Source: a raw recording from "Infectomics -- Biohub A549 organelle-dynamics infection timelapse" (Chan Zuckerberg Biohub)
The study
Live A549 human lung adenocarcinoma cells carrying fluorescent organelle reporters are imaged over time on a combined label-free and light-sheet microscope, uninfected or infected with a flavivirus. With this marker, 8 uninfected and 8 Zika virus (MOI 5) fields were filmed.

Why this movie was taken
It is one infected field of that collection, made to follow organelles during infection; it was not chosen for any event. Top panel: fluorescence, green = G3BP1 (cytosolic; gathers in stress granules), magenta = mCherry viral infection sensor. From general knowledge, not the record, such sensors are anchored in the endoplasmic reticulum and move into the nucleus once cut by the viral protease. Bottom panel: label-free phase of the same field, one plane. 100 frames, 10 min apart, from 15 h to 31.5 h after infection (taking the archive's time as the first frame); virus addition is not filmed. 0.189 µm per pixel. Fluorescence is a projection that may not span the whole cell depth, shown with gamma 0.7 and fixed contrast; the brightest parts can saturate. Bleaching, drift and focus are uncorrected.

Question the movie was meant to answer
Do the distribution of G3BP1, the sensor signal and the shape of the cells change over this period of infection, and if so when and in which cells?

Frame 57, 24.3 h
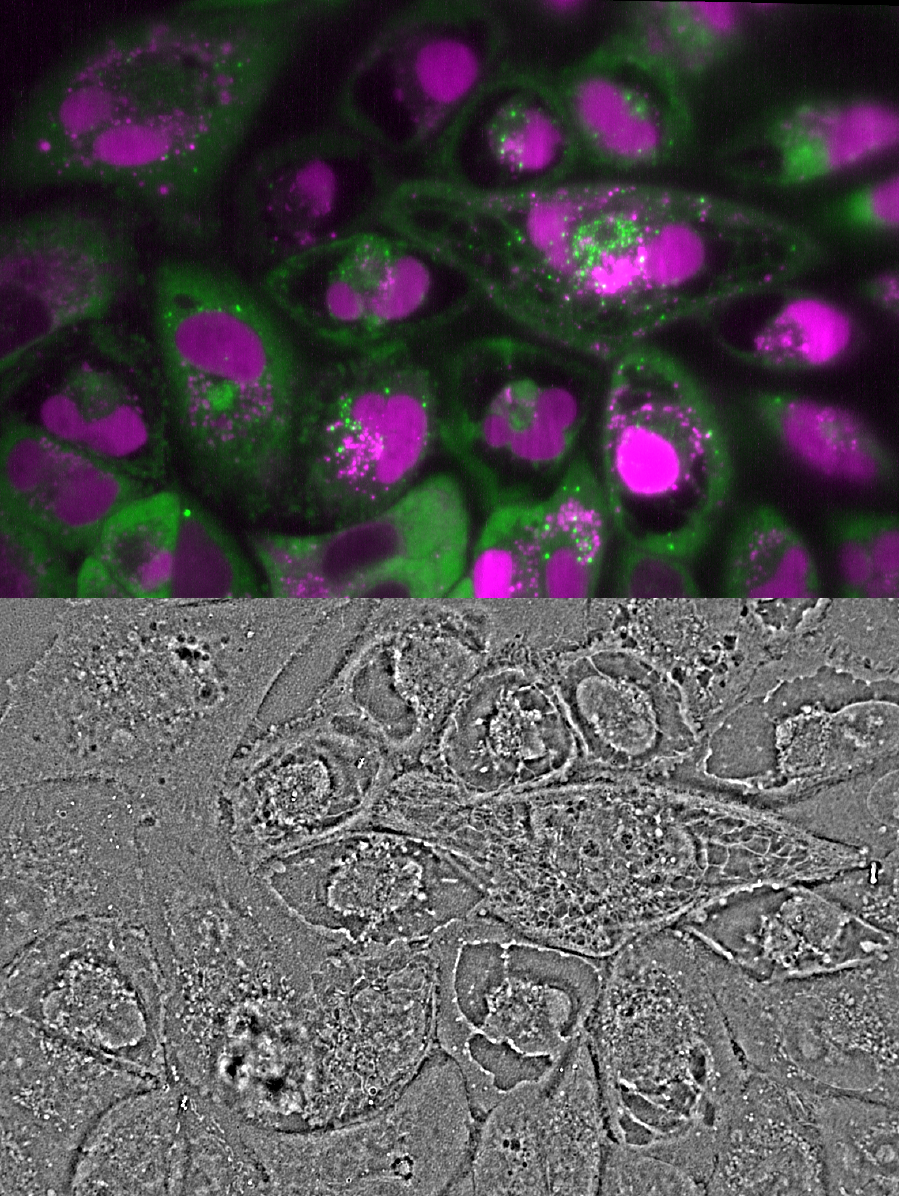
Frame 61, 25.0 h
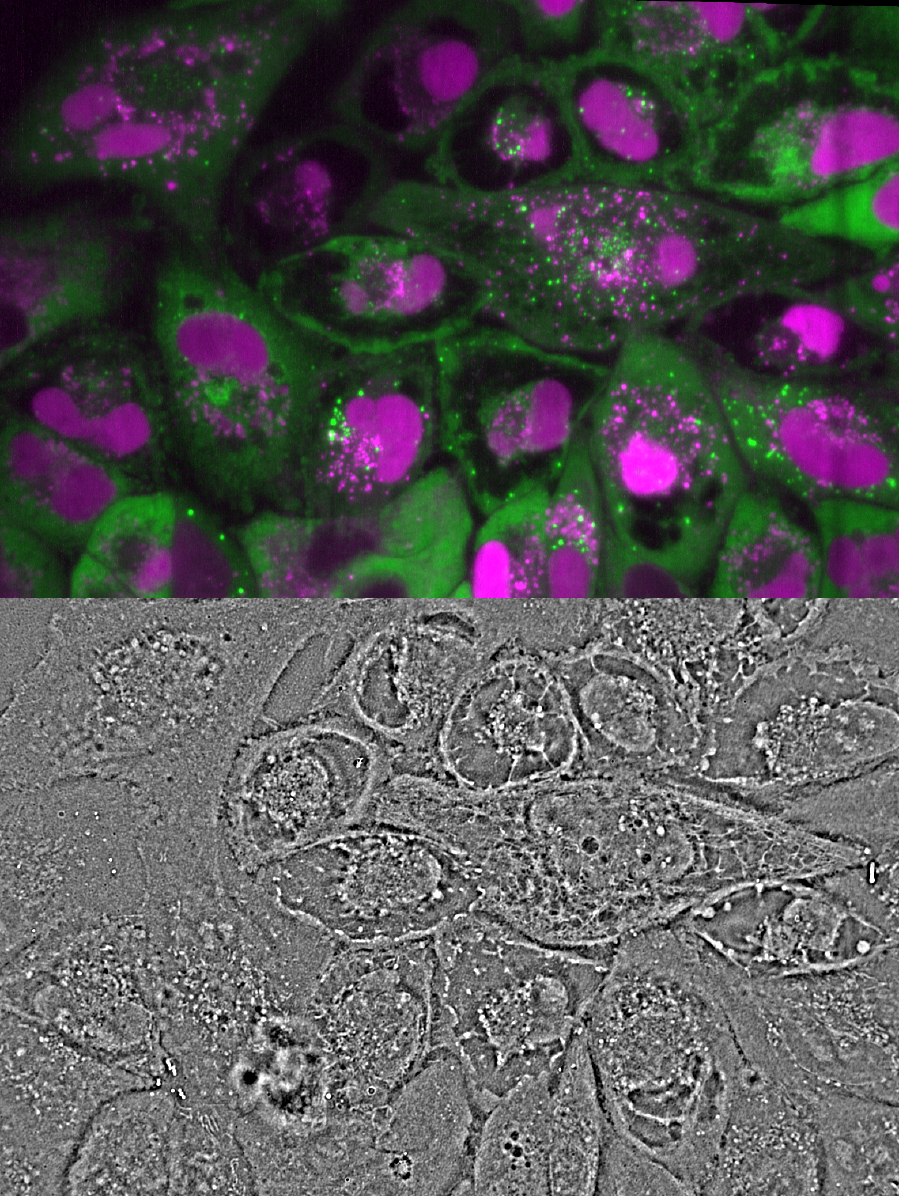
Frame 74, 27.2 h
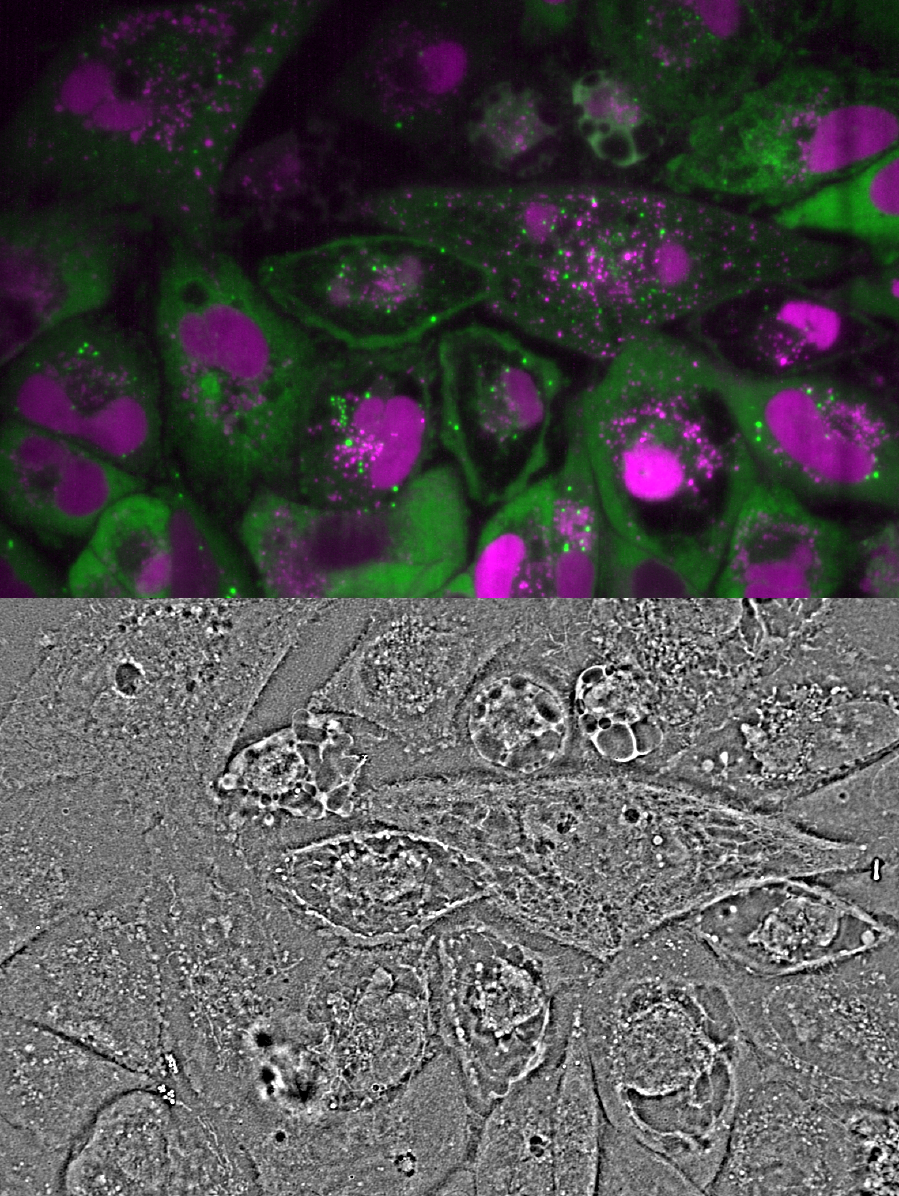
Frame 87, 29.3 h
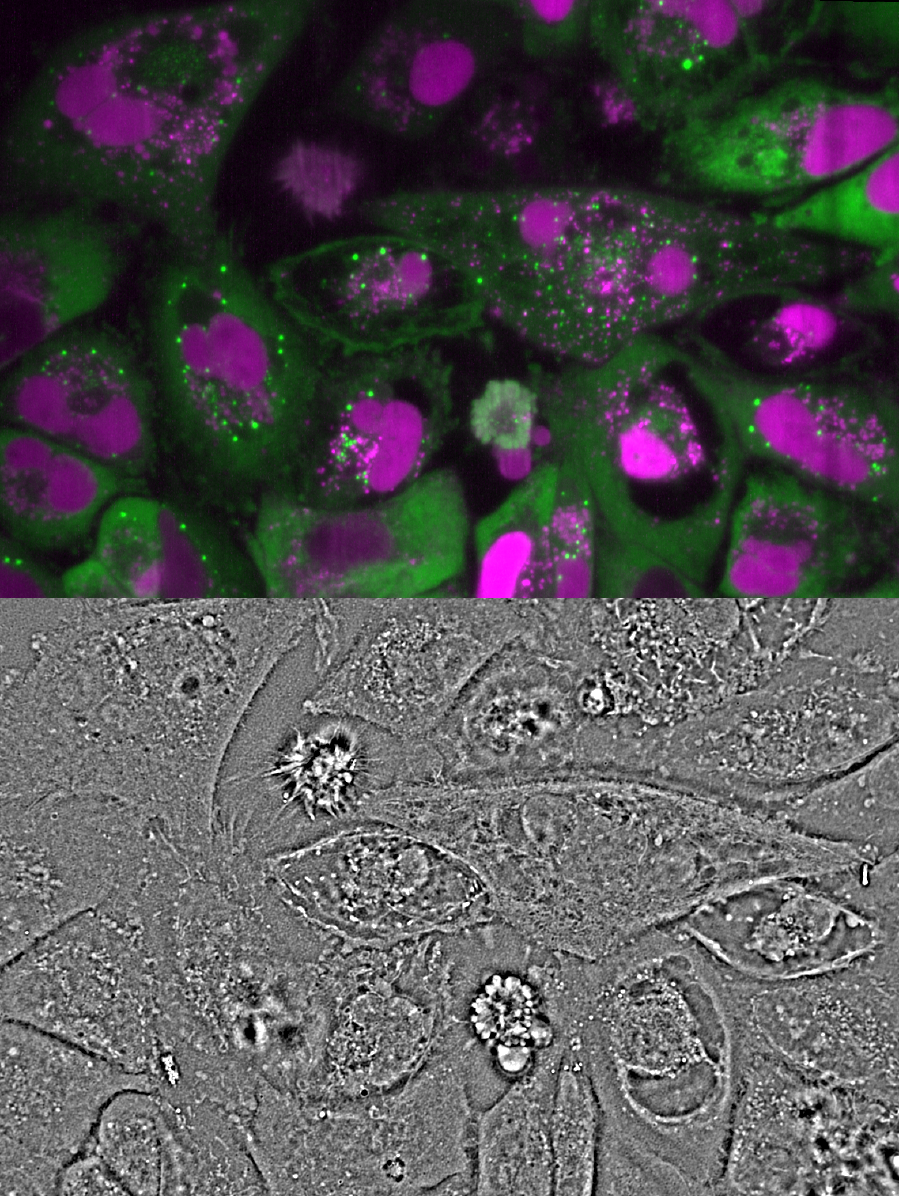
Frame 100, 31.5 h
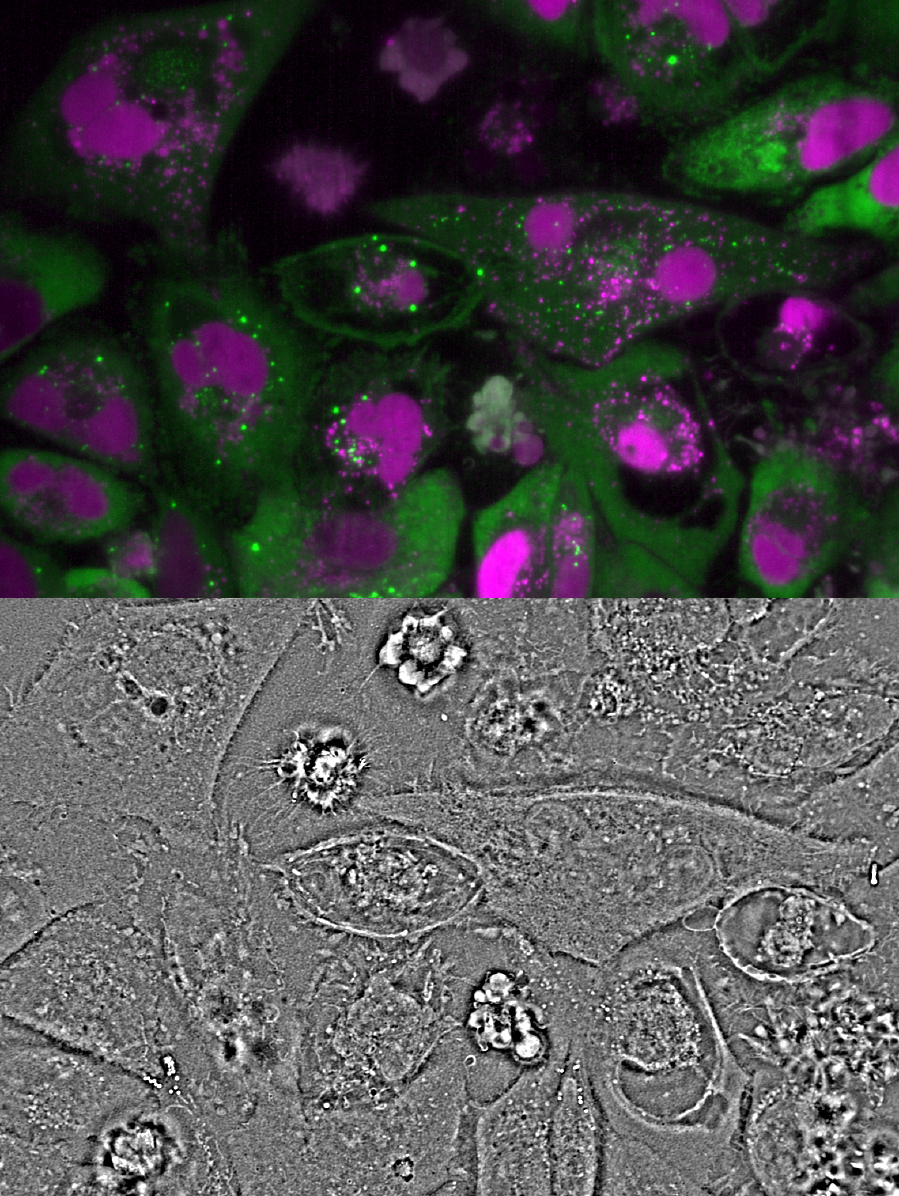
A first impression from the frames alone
Extensive vacuolation reverses, but reversal does not predict survival. Seen: the upper-right cell is reduced largely to a G3BP1 rim at about 22.5-23.2 h, then G3BP1 re-enters from 24.8 h and the cell stays spread to 31.5 h. Its refilled cytoplasm is reticulated in G3BP1. The upper-left cell also loses its vacuoles and survives, whereas the G3BP1-poor top cell loses them by 26.5 h and dies near 29.8 h. Inference: swelling is a regulated or osmotic state that can be undone, and it is separable from death commitment. Compartments could shrink, fragment into small ones or discharge.

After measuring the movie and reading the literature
Cells hollowed out during Zika infection can refill
In five hand-picked Zika-infected lung cells, large clear spaces that had hollowed out the cytoplasm closed again within hours; three of these cells were still alive when filming ended and two had died.

What could not be tested comes first: there is no 3D volume, no marker of the compartment, no intervention and no complete count of fates. The claim that swelling is regulated or osmotic is therefore untested, and the survival claim rests on very few cells.

Zika virus is known to fill infected cells with large vacuoles, attributed to the endoplasmic reticulum, that end in a paraptosis-like death. The question is whether such spaces can close again.

In five hand-picked cells they do. In the upper-right cell, cytosol is pushed to a thin rim and organelles are packed against the nucleus. In a fixed box inside the space, G3BP1 relative to the rim falls from 0.62 (19.8 h) to 0.15 (23.5 h) and returns to 0.86 (29 h); raw intensity returns too. The organelle edge in label-free phase starts moving back before the fluorescence focus jump at frames 57-58. The upper-left cell loses most vacuoles by 23.8 h and is alive at the end. The top cell loses its space by 27.2 h, slightly later than reported, and dies between 29.5 and 29.8 h. Two other fields of the same well each hold one cell that opens and closes within about 2 h; one stays alive, one dies 9-10 h later.

Much counts against generality. In the main field seven other large-void cells did not fully close: three died open, one partly refilled and died, three were alive with spaces open or partly open. In well B2, two fields gave no full reversal, only one partial refill. One control field, nine frames viewed, showed no such spaces. Two cruder measures failed to show the recovery: broad-box dark area stayed high, and phase texture was as low at frame 90 as in the void; neither separates void from smooth background or cytoplasm.

Could the projection produce it? Focus, drift and bleaching do not explain a fall and return seen in both channels at different times in different cells. A void moving out of the projected depth remains possible, about 15%; G3BP1 regaining its earlier level argues against it.

So reversal is seen; its cause is not. Two of five closed cells died against four of seven not fully closed in the main field, which shows only that closing does not guarantee survival. Whether it raises the odds is unknown.

Transient vacuolation is itself known. What may be new is spontaneous closing in single Zika-infected cells, not found in a limited search that lacked the key primary paper.

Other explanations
(a) Voids persist outside the projected slab and cytosol only reoccupies it: about 15%. For: projection may not span the depth, phase is one plane, no 3D. Against: organelles and G3BP1 return together; box G3BP1 returns to its earlier raw level; spaces were dark in the shifted slab at frames 57-58.
(b) Focus or registration change makes the refill: under 5%. For: slab jump at 57-58 just before it in the upper-right cell. Against: phase edge already moving at 52-55; other cells close at frames 38-54.
(c) Field-wide outside trigger near 24.3 h: about 10%. For: upper-right, top and lower-centre (partial) cells begin closing at about 58-64. Against: upper-left closes at 46-54, the two other C2 fields at 38-42, and several cells in main stay open throughout.
(d) Space is extracellular, under a retracted edge: about 5%. Against: continuous G3BP1 rim and strands across the space.
(e) Reversal is only an interval before a later death: about 40%, cannot be separated. Top cell died about 2.7 h after closing, the C_2_000000 cell 9-10 h after; the other three are censored.

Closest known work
Nearest opened: PMC6971992 (passages), a review reporting, from time-lapse and EM by Monel et al. 2017 (EMBO J; not opened, not found by title search), extensive ER-derived vacuoles in Zika-infected cells that 'eventually resulted in' paraptosis-like death. Same: virus and gross morphology. Left as possibly new: spontaneous closing in single infected cells; whether Monel shows it is untested.
PMC5342458 (opened, passages): divides vacuolation into transient (osmotic, weak bases) and irreversible (ending in death, including many viruses); SV40 has an early transient and a late irreversible wave. Same: vacuolation can reverse. Differs: late viral vacuolation is classed as irreversible.
PMC11581322 (opened, passages): BK polyomavirus, transient vacuoles of enlarged endo-lysosomes after massive uptake, no gross cytopathic effect. Differs: virus, timing, compartment.
PMC9555206 (abstract only): heparin inhibits formation of Zika-induced vacuoles; prevention, not reversal.

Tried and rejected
Automatic dark-area counts in broad boxes counted extracellular gaps and did not track the void seen by eye; in the upper-right cell they showed no recovery. Replaced by a fixed box in the void. Phase texture SD was dropped as proof because void and normal smooth cytoplasm give similar values. Neighbour-normalised green is invalid (neighbour left its box); seeded area leaks from frame 61. Synchronous trigger looked for, not supported. Two montage crops in a check missed their intended cells and were not used. No survival analysis: too few cells, hand-picked, censored.

